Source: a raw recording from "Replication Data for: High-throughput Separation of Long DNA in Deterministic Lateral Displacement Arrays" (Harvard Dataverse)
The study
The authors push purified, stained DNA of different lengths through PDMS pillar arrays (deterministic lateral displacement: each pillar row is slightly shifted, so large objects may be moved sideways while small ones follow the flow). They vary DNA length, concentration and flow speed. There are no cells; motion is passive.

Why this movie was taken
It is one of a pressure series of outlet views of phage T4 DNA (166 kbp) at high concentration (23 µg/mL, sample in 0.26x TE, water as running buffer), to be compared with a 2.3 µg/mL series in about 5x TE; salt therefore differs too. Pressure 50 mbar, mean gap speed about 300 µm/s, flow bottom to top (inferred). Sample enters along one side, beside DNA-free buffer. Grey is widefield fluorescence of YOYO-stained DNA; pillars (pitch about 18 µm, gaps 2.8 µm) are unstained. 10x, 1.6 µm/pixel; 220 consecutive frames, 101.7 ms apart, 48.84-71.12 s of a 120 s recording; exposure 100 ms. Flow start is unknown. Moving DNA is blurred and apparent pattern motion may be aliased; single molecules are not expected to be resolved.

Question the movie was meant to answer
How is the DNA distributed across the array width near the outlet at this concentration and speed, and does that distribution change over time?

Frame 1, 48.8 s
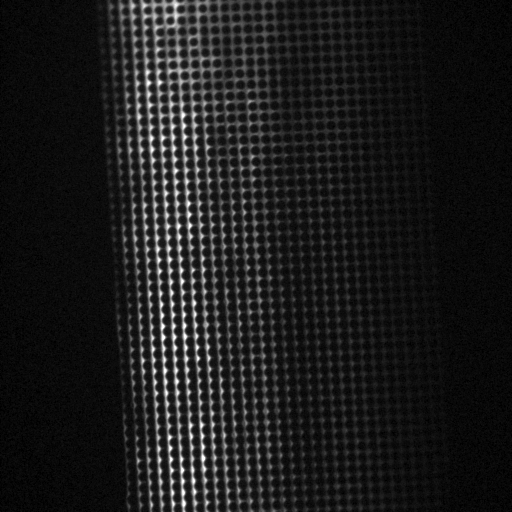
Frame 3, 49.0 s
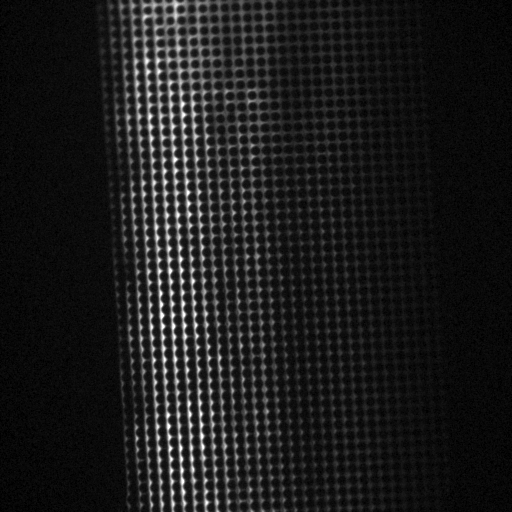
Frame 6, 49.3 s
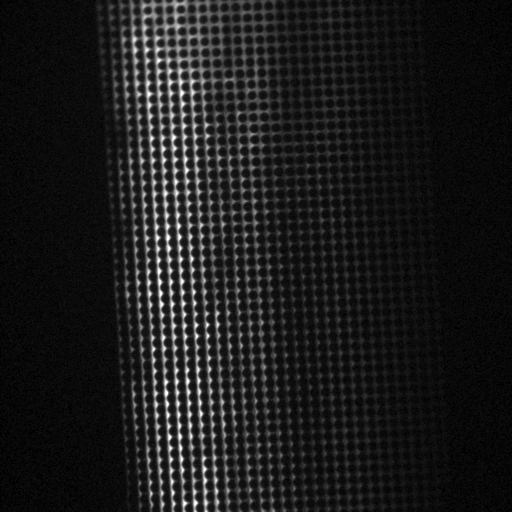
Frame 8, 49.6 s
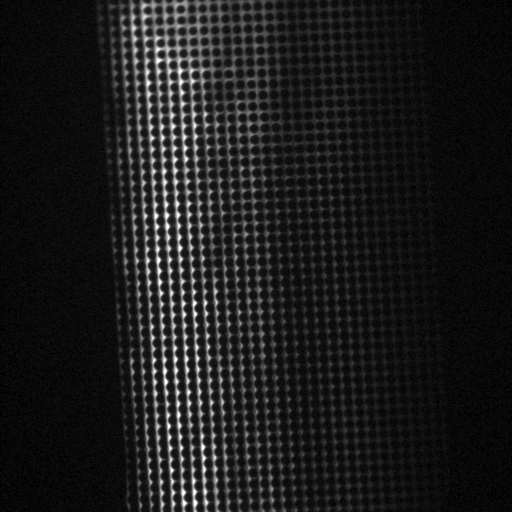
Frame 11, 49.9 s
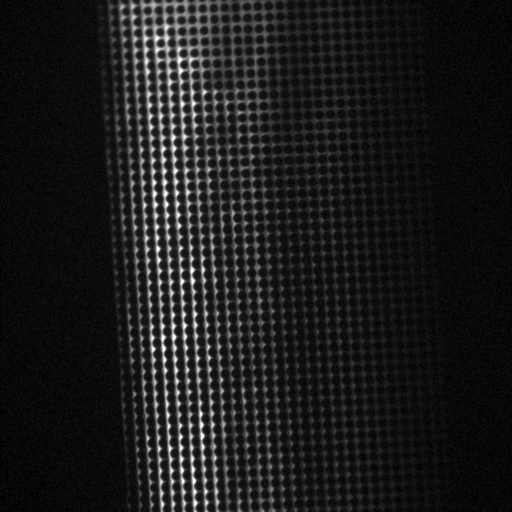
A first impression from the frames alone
DNA fronts brake to about half speed only on the inner flank near the outlet, and pile up there. Seen: fronts travel at about 190-250 µm/s upstream in these lanes but creep at about 70-100 µm/s near the outlet, while fringe segments pass with little slowing. The kymograph's slanted streaks flatten downstream. Brightest accumulations sit where the streaks flatten. Established: passively carried features follow the fluid, whereas a crowding or elastic front may move differently from the molecules. Inference: a local jam of overlapping coils or a viscoelastic front, restricted to the side of the band facing dilute solution. A purely geometric slowing at the array end should affect all lanes, and the fringe largely escapes it. The earlier comparison with 10 mbar (about 15% slowing) suggests dependence on flow speed, which is not shown in this movie.

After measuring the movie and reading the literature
Dense DNA stream slows and spreads near outlet
Near the exit of a pillar array, bright and dark patches in a dense DNA stream slow to about a third of their upstream speed along one oblique zone, spread sideways and fill the normally empty spaces between pillars; a fixed local disturbance of the flow is a likelier cause than a jam made by the DNA itself, but the decisive test could not be run.

The test that would settle the cause, tracers or matched-salt dilute DNA in the same field, or a view of the outlet itself, could not be run. What follows separates what is seen from what is inferred.

Stained T4 DNA runs up this array in lanes between pillars, leaving dark spaces between successive pillars of each column. The first reader saw patches brake near the outlet on the side facing dilute solution. That is real. Followed along each lane, patches travel at 174-244 µm/s upstream but at 63-101 µm/s in lanes 3-8 at the last rows. Over identical rows the wall-side fringe keeps 87% of its speed and the flank 34%; the flank is slower in 5 of 5 time blocks, although shorter single-lane blocks are too noisy in two of five.

The shape differs from the description. The slow zone is oblique, from lane 7 at rows 1-3 to lanes 13-14 at rows 10-12, and lanes 14-15 beyond it are not slowed. Two changes accompany it. DNA invades the spaces between pillars, the fill ratio rising from 0.15 to 0.69, highest along the same line. And fronts spread sideways, increasingly towards the exit (right-minus-left drift 2 to 35 µm/s). Brightness rises so that brightness times speed falls only 20-25%: the pile-up is mostly what slowing alone gives.

I favour a fixed local disturbance of flow, such as an outlet divider or partial obstruction out of view. The zone is steady, and it is strongest in lanes of intermediate or low DNA concentration, not the densest, where a crowding jam should sit. Slowing also occurs at 10 mbar, though there the flank (0.56) hardly differs from the fringe (0.68). A local outlet feature need not slow every lane, so the first reader's argument against geometry does not hold.

Evidence against me: slowing appears in 2 of 2 dense movies and 0 of 3 dilute ones, in lanes and rows matched by a wall step (lanes 6-12: 0.97-1.35). But that step probably repeats every 50 rows, salt differs, and the dense-sample device may have been fouled. Also, measured sideways drift is smaller than flow conservation would need, so pattern and fluid speed may differ. Concentration effects therefore remain possible.

The source reports instabilities at about 1 mm/s and above, not lane speeds or braking at 50 mbar. The nearest paper opened describes fixed stagnant zones in disordered arrays (PMC10893274); boundary-disturbed flow is also known (PMC11506467). I found no report of this exit zone, but the closest 2023 Lab Chip paper was not available. Its practical meaning is a caution: distributions read in the last dozen rows of this view are taken where the stream is slowing and spreading.

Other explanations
(1) Concentration-dependent (viscous, elastic or entanglement) local slowing, as the first reader proposed: about 22%. For: 2 of 2 movies at 23 µg/mL, 0 of 3 at 2.3 µg/mL. Against: strongest where DNA is of intermediate or low concentration; steady; already at 10 mbar; salt differs; rows may be mismatched.

(2) DNA leaves fast lane cores for slow spaces between pillars, or slow layers near floor or roof, with little change in fluid flow: about 18%. For: filling and slowing coincide; sampling the whole open cell at 300 µm/s in a 2.8 µm gap would give roughly 105 µm/s (inference from listed dimensions). Against: slowest lanes reach 57-72 µm/s; lanes 14-15 in the filled region stay fast; in dilute 50-100 mbar movies sideways streaks occur where patterns are faster. May also follow from the preferred explanation.

(3) Aliasing, optics or illumination: under 5%. Against: continuous lag ridge, sharp pillar shadows in the zone, stable blocks.

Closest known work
Nearest opened: PMC10893274 (passages): DNA waves, vortex pairs and shedding in pillar arrays, and stagnant zones fixed in place in disordered arrays. Same: fixed local zones of altered flow in DNA solution. Differs: within a disordered array and low in DNA; here a regular array near the exit, with DNA brightening. Left as new: the exit position, oblique shape and lane-by-lane speed ratios.

PMC9611613 (source, opened): same data; instabilities at much higher speed; no lane speeds.

PMC10603618 (opened, passages): viscoelastic instability generated at the inlet channel-to-array transition, gone at the outlet; triangular pillars, high flow. Same: an array-end effect.

PMC11506467 (opened, passages): DLD side walls disturb streamlines and separation. Same: boundary makes flow non-uniform; no DNA or exit slowing.

Strom et al. 2023 Lab Chip ('Short and long-range cyclic patterns...'): seen only as a reference in PMC10893274; not found in the search, not opened, so it could contain this.

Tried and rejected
- Speed fit with linear lag interpolation: peak-locked at 174 µm/s; parabolic sub-frame peaks used instead.
- Lee-fill ratios for dilute movies: rejected because lattice phase drifted; unit-cell composites used. At 10 mbar dilute DNA keeps to its lanes; at 50-100 mbar sideways streaks appear in the lowest rows, where patterns are faster, so filling alone does not imply slowing.
- Dilute 50 and 100 mbar patterns are faster in rows 30-45 than downstream (about 250 to 150 µm/s at 50 mbar): unexplained, possibly stretched molecules or aliasing. So speed changes along the array are not unique to the dense samples.
- Single-lane drift: leftward values are mostly within error of upstream; only the pooled right-minus-left difference is used.
- At 10 mbar, high concentration, single-lane speeds are often unusable.
- Flow bookkeeping: inconclusive.
- The first reader's 15% slowing at 10 mbar was not reproduced: about 32% (fringe) and 44% (flank), noisily.

